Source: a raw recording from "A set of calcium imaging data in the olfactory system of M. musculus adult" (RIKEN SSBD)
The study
In vivo two-photon GCaMP imaging of the adult mouse olfactory system, from sensory neuron cell bodies to olfactory bulb neurons, comparing activity during nasal airflow and during odors.

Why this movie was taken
It is one trial of a series on mechanosensory (airflow) responses, not chosen for what it shows. It films olfactory sensory neuron cell bodies in the epithelium of a living mouse; site and odor use are inferred from the folder name "OE_odor". GCaMP (variant not recorded) brightens when calcium rises. Artificial sniffing is inferred at one cycle per 0.6 s. An unnamed odor probably follows; its onset is not recorded and is estimated at about 49 s from other sampled trials of the series. Both panels show the same 509 x 24 µm strip, 0.66 µm per pixel. Top: fluorescence, gray. Bottom: dF/F against the 42-47 s mean, blurred 3 µm: black no change, red +18%, yellow +48%, white +90% or more, blue -15%, cyan -30%. The 282 frames, 0.106 s apart, each average 3 scans and cover 30.0-59.8 s of a 60 s recording. No motion or bleaching correction; airflow may move the tissue.

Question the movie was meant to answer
Does calcium in these cell bodies change during artificial sniffing or the probable odor period, and if so when and in which cells?

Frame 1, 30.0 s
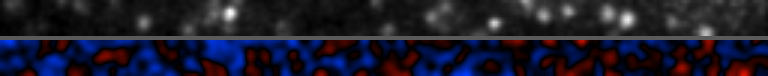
Olfactory sensory neurons pack their cell bodies into the epithelium of the nasal cavity, each sending a dendrite with cilia into the mucus and an axon to the olfactory bulb. From other work, each mature neuron expresses essentially one odorant receptor. Binding raises cAMP, which opens cyclic-nucleotide-gated channels; calcium enters the cilia, and depolarization and spiking bring more into the soma, where GCaMP reports it. Many of these neurons also respond to pressure through the same cAMP cascade, so airflow alone may excite them. This trial asks whether artificial sniffing, and then probably an odor, raises somatic calcium, and in which cells.

For now the neurons show no clear collective response. About a dozen somata stand out against dimmer neighbours, but brightness alone cannot separate high resting calcium from strong GCaMP expression or better focus. Relative to the 42-47 s reference, the tissue is a patchwork of weak rises and falls that mostly ignore cell outlines, as expected from noise or slight tissue movement. The brightest soma in the left half lies in a patch slightly below its later level, too small a difference to call inhibition. One frame also cannot reveal any rhythm locked to the 0.6 s airflow cycle.

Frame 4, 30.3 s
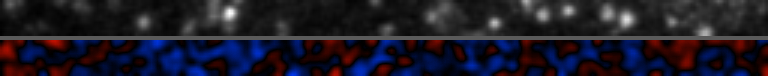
The neurons show no calcium response over these 0.3 s. The same somata stay lit at nearly the same brightness, while the weak rises and falls around them rearrange from one frame to the next, often reversing sign within 0.1 s and crossing cell borders. Somatic calcium would not be expected to behave this way: from other work, calcium takes time to be pumped out and GCaMP releases it slowly, so a real transient should stay within one soma and fade over several frames. This supports the earlier reading of noise, with perhaps a little tissue movement, since some somata change shape slightly while keeping their places.

The interval spans only about half of the inferred airflow cycle, so it cannot exclude a small response locked to airflow. If sniffing is already under way, any drive it gives these neurons is too weak or too steady to show here.

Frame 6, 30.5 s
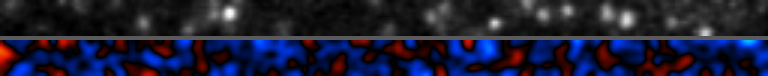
The neurons still show no collective calcium response. The same somata stay lit in place, and relative to the reference the tissue now leans slightly below baseline along most of the strip. A shift shared by so many cells with different receptors is more likely a small change in focus or tissue position than calcium falling in all of them.

Not every difference now reverses within 0.1 s. The strongest two, a rise at the left end and a dip at the upper border near the right end, strengthen over these frames, but both touch the edge of the imaged strip, where tissue sliding a micrometre or so in or out of view, perhaps with airflow, could produce them. One soma is more interesting: the left member of the bright pair in the right half carries a weak rise in both later frames that roughly follows its outline. It is small enough to be noise or movement, so it becomes a calcium transient only if it grows or decays slowly within that cell.

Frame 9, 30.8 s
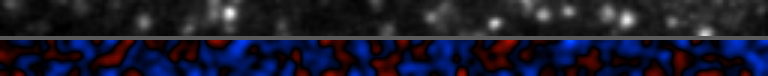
The neurons remain without a detectable calcium response, and the candidate transient from the last note fails its test. The left member of the bright pair in the right half drops from weakly above to slightly below its reference within 0.1 s and does not recover its rise. A soma that had taken up calcium should instead have faded over several frames, so noise or slight movement is the better reading. The border changes at both ends also vanish in that first step, and the general lean below baseline weakens and then partly returns, too quickly for calcium clearance shared by many cells.

The record so far, about 0.8 s, now exceeds one inferred airflow cycle, and no soma shows a clear rise and decay in it. If sniffing is under way, a single cycle does not raise somatic calcium above this noise. A small response locked to airflow would emerge only by averaging many cycles.

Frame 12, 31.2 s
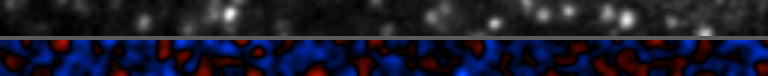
The neurons still show no lasting calcium response, but the bright pair in the right half earns another look. Both somata rise weakly at 31.0 s along their own outlines. The left one strengthens to about 11% above reference at 31.1 s, up to 15% at its centre, and by 31.2 s only a faint, less cell-shaped rise remains. Its earlier weak rise came at 30.4 s, about 0.6 s before, close to one inferred airflow cycle.

Two repeats are not yet a rhythm, and airflow could also shift focus once per cycle. Focus is the stronger rival here: at both 30.4 s and 31.0-31.1 s the tissue beyond the pair dips by 4-5% just as the left soma brightens, and that soma loses its latest rise within 0.1 s, faster than expected for calcium clearance. Further rises in the pair at the airflow period, without an opposite dip around it, would favour mechanosensory calcium entry.

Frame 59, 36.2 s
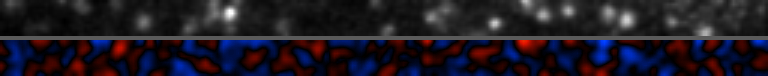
The neurons have gained no lasting calcium signal over these five seconds: the same somata are lit at similar brightness. What has become clearer is a shared swing close to the inferred airflow period. Tissue beyond the bright pair, at the right end, falls below reference at 35.3 s, rises above it by 35.4-35.5 s, falls again at 35.8 s and is partly above it at 36.0 s. So many cells reversing together within about 0.1-0.2 s is too fast for calcium clearance, so airflow is probably moving this part of the epithelium through the focal plane.

That weakens the mechanosensory reading of the pair. Both somata rise at 35.3 s, and the left one weakly again at 35.8 s, just when the surrounding tissue is darkest; by 36.2 s the left one is below reference. Bright cells rising while their surroundings dim suggests sharper focus more than calcium entry, although a small calcium component could still be hidden beneath the movement.

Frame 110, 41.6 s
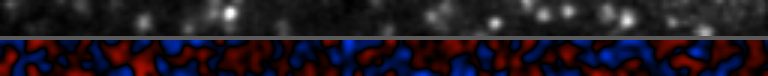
The neurons end this interval with no lasting change in somatic calcium: the same somata are lit as at 36.2 s, at similar brightness, and none has accumulated signal over many inferred airflow cycles. Slow recruitment by repeated sniffing is therefore not visible here.

The bright pair in the right half still pulses. Both somata rise at 40.7 s, fall below reference by 40.8-41.0 s, rise again at 41.1-41.2 s and are down by 41.5 s, close to the airflow period. Yet the pair does not pulse alone. The surrounding tissue dims as they brighten and brightens as they dim, other bright somata to their left join some of the rises, and the soma at the lower border alternates between compact and diffuse. Cells with different receptors swinging together within 0.1-0.2 s, too fast for calcium clearance, point to airflow probably moving the epithelium through focus. A small mechanosensory calcium component could remain hidden under that motion.

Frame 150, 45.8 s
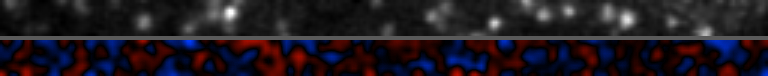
The neurons reach 45.8 s without any lasting calcium gain: the same somata are lit at similar brightness in the raw fluorescence. That comparison matters because this moment lies inside the 42-47 s reference, which pulls the average difference toward zero.

The opposed swing persists. The left soma of the bright pair rises at 44.6-44.7 s, falls below reference at 45.0-45.1 s and rises again by 45.4-45.5 s, with its partner following less clearly, while the tissue beyond them does the reverse. Much of the strip now shares the brightening at 45.0-45.1 s and the dimming by 45.4-45.5 s, so the motion probably involves the epithelium widely. Even the strongest rise, at the upper border near the right end, is gone within about 0.2 s, too fast for somatic calcium clearance.

These neurons therefore approach the estimated odor time without resolvable recruitment by airflow. An odor response should stand out as a rise confined to particular somata and outlasting several cycles.

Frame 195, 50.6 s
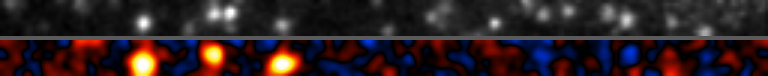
Three neurons in the left half have now taken up calcium, the first clear response of the trial. All three start together at about 48.5 s, half a second before the estimated odor time, which was itself inferred only from signal timing; if odor is the cause, it had probably reached the epithelium by then. Each rise fills one soma and lasts about 2 s, over three airflow cycles, while the surrounding tissue keeps flickering. The brightest soma in the left half touches the middle responder yet stays near its reference, which argues against motion and suggests selectivity by receptor rather than position; the bright pair does not join either.

The three climb at different rates. The rightmost, barely visible before, is already about 60% above reference at 48.8 s and near a plateau by about 49.8 s. The other two stand at only 20-25% at 48.8 s and still climb at 50.6 s, when the leftmost reaches the 90% limit of the scale at its centre. Receptors with different sensitivity or odor access probably drive the cAMP cascade and spiking at different rates, with calcium entry outpacing clearance. A weaker rise at the upper left border, averaging about 14% by 50.6 s, is probably a fourth cell cut by the edge.

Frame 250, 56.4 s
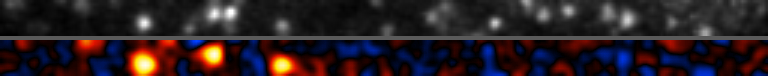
The three responders pass their calcium peak in this interval and still hold raised calcium at 56.4 s, about 8 s after onset, while no other soma with a clear outline has joined. Averaged over airflow cycles, the rightmost keeps its plateau to about 51-52 s, the leftmost peaks near 51.4 s and the middle one near 52.2 s. Such persistence over many airflow cycles strengthens the reading of a selective, probably odor-driven response.

The responders now decline at different rates. By 56.4 s the outer two retain roughly 60% of their peak rise, the middle one about 80%. Their neighbours show no matching loss, so bleaching alone is unlikely. Clearance now probably exceeds entry, either because odor is leaving the mucus or because calcium feedback is desensitizing the cAMP cascade and its channels; without a recorded offset, these cannot be separated.

The weak rise at the upper left border flickers with the tissue but averages 14-22% throughout, over a dim soma, so a fourth responder is likely. The right half still flickers, including a shared dip at 56.3 s that largely reverses within 0.1 s, as motion would.

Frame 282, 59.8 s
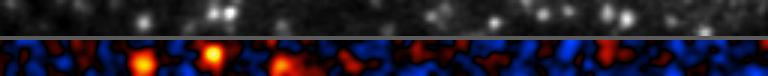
The three responders still hold calcium well above reference at 59.8 s, about 11 s after onset. Averaged over airflow cycles, all three have eased further since 56.4 s: the leftmost to about half of its peak rise, the rightmost to little more than half and the middle one to about 70%. Clearance therefore outpaces entry only modestly, with odor probably still present or calcium slow to leave.

The outer two weaken at 59.3 s, strengthen by 59.4-59.6 s and weaken again by 59.7-59.8 s. Odor arriving with each sniff could pulse calcium entry, but these drops are too fast for clearance and accompany tissue dimming, while the bright right-half pair swings oppositely. The swing in these two cells is also no larger, relative to their brightness, than before the response, so motion through focus explains it without pulsed entry. The border cell follows the same swing: its last frame, near reference, falls where the tissue dims, and its average remains about 12-18% above reference.

The trial therefore shows selective, probably odor-driven calcium in three neurons, and likely a fourth at the edge, without a separable airflow response.

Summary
Olfactory sensory neurons convert receptor activation into cAMP, channel opening and spiking, and the resulting calcium entry reaches the soma, where GCaMP reports it. From 30.0 s to about 48.5 s the same somata stayed lit without any clear calcium gain. A weak swing at 0.60 s, matching the inferred airflow period, ran through the whole recording. Some somata, including the bright right-half pair, brightened exactly when the surrounding tissue and other somata dimmed, with almost nothing in between, so airflow probably moved the epithelium through focus.

At about 48.5 s three left-half neurons began to take up calcium together. The rightmost rose within a few tenths of a second and was near its plateau by 49.8 s; the other two climbed over 2.5-4 s, to peaks near 51.4 s (leftmost) and 52.2 s (middle). All then declined slowly and were still raised at 59.8 s. The slow decline over about 8 s probably reflects continuing odor drive, partly offset by adaptation and clearance. A fourth cell, cut by the upper left border, probably responded weakly. Most visible somata never joined.

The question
The movie answers partly. For the probable odor period, the answer is clear: calcium rises in three left-half neurons from about 48.5 s, and persists to the end. The fourth, at the border, averages 14-22% above reference after 50 s and is likely. The same three somata and the border cell respond from about the same time in three other trials of this field, so the response is repeatable. The unrecorded odor onset leaves the cause probable; the shared start suggests that odor arrived slightly before the 49 s estimate.

For artificial sniffing, 30.0-48.4 s shows no calcium response separable from motion. Signal at the airflow period that is out of step with the motion stays below about 3% everywhere, but a response exactly in step with the motion, or a steady elevation already present in the reference, would be missed. A strip-wide creep of about 2%, and 4-5% in a few somata, between the first seconds and the reference cannot be separated from drift.

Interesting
1. The three responders lie within about 90 µm of each other along a 509 µm strip. They could share local odor access, or chance could have placed them there. In other work, neurons with the same receptor are interspersed among others within broad zones rather than clustered (PMC9240688), so a shared receptor is not the obvious reason. I am sure of the spacing but not its cause. Mapping responders over wider fields with several odors, then identifying their receptors, would test this.

2. The responders rise and recover at different rates. The rightmost reaches half its peak at about 48.7 s, the other two only at about 49.6-49.7 s; near the end the outer two keep about 50-57% of their peak rise and the middle one about 70%. The rightmost cell's faster rise and the middle cell's slower decline recur in the other three trials, so I am fairly sure that they belong to the cells. Receptor affinity, odor access, desensitization or calcium extrusion could differ. A recorded odor offset and several concentrations would separate these causes.

3. Several of the brightest somata, including one touching the middle responder, showed no clear response, whereas the rightmost responder was barely visible at rest. Bright cells may simply lack a suitable receptor, or have high resting calcium or GCaMP expression that compresses dF/F. I am sure of the observation but not its cause. A calcium-independent second fluorophore, an odor panel and forskolin, which raises cAMP directly, would test whether they can respond.

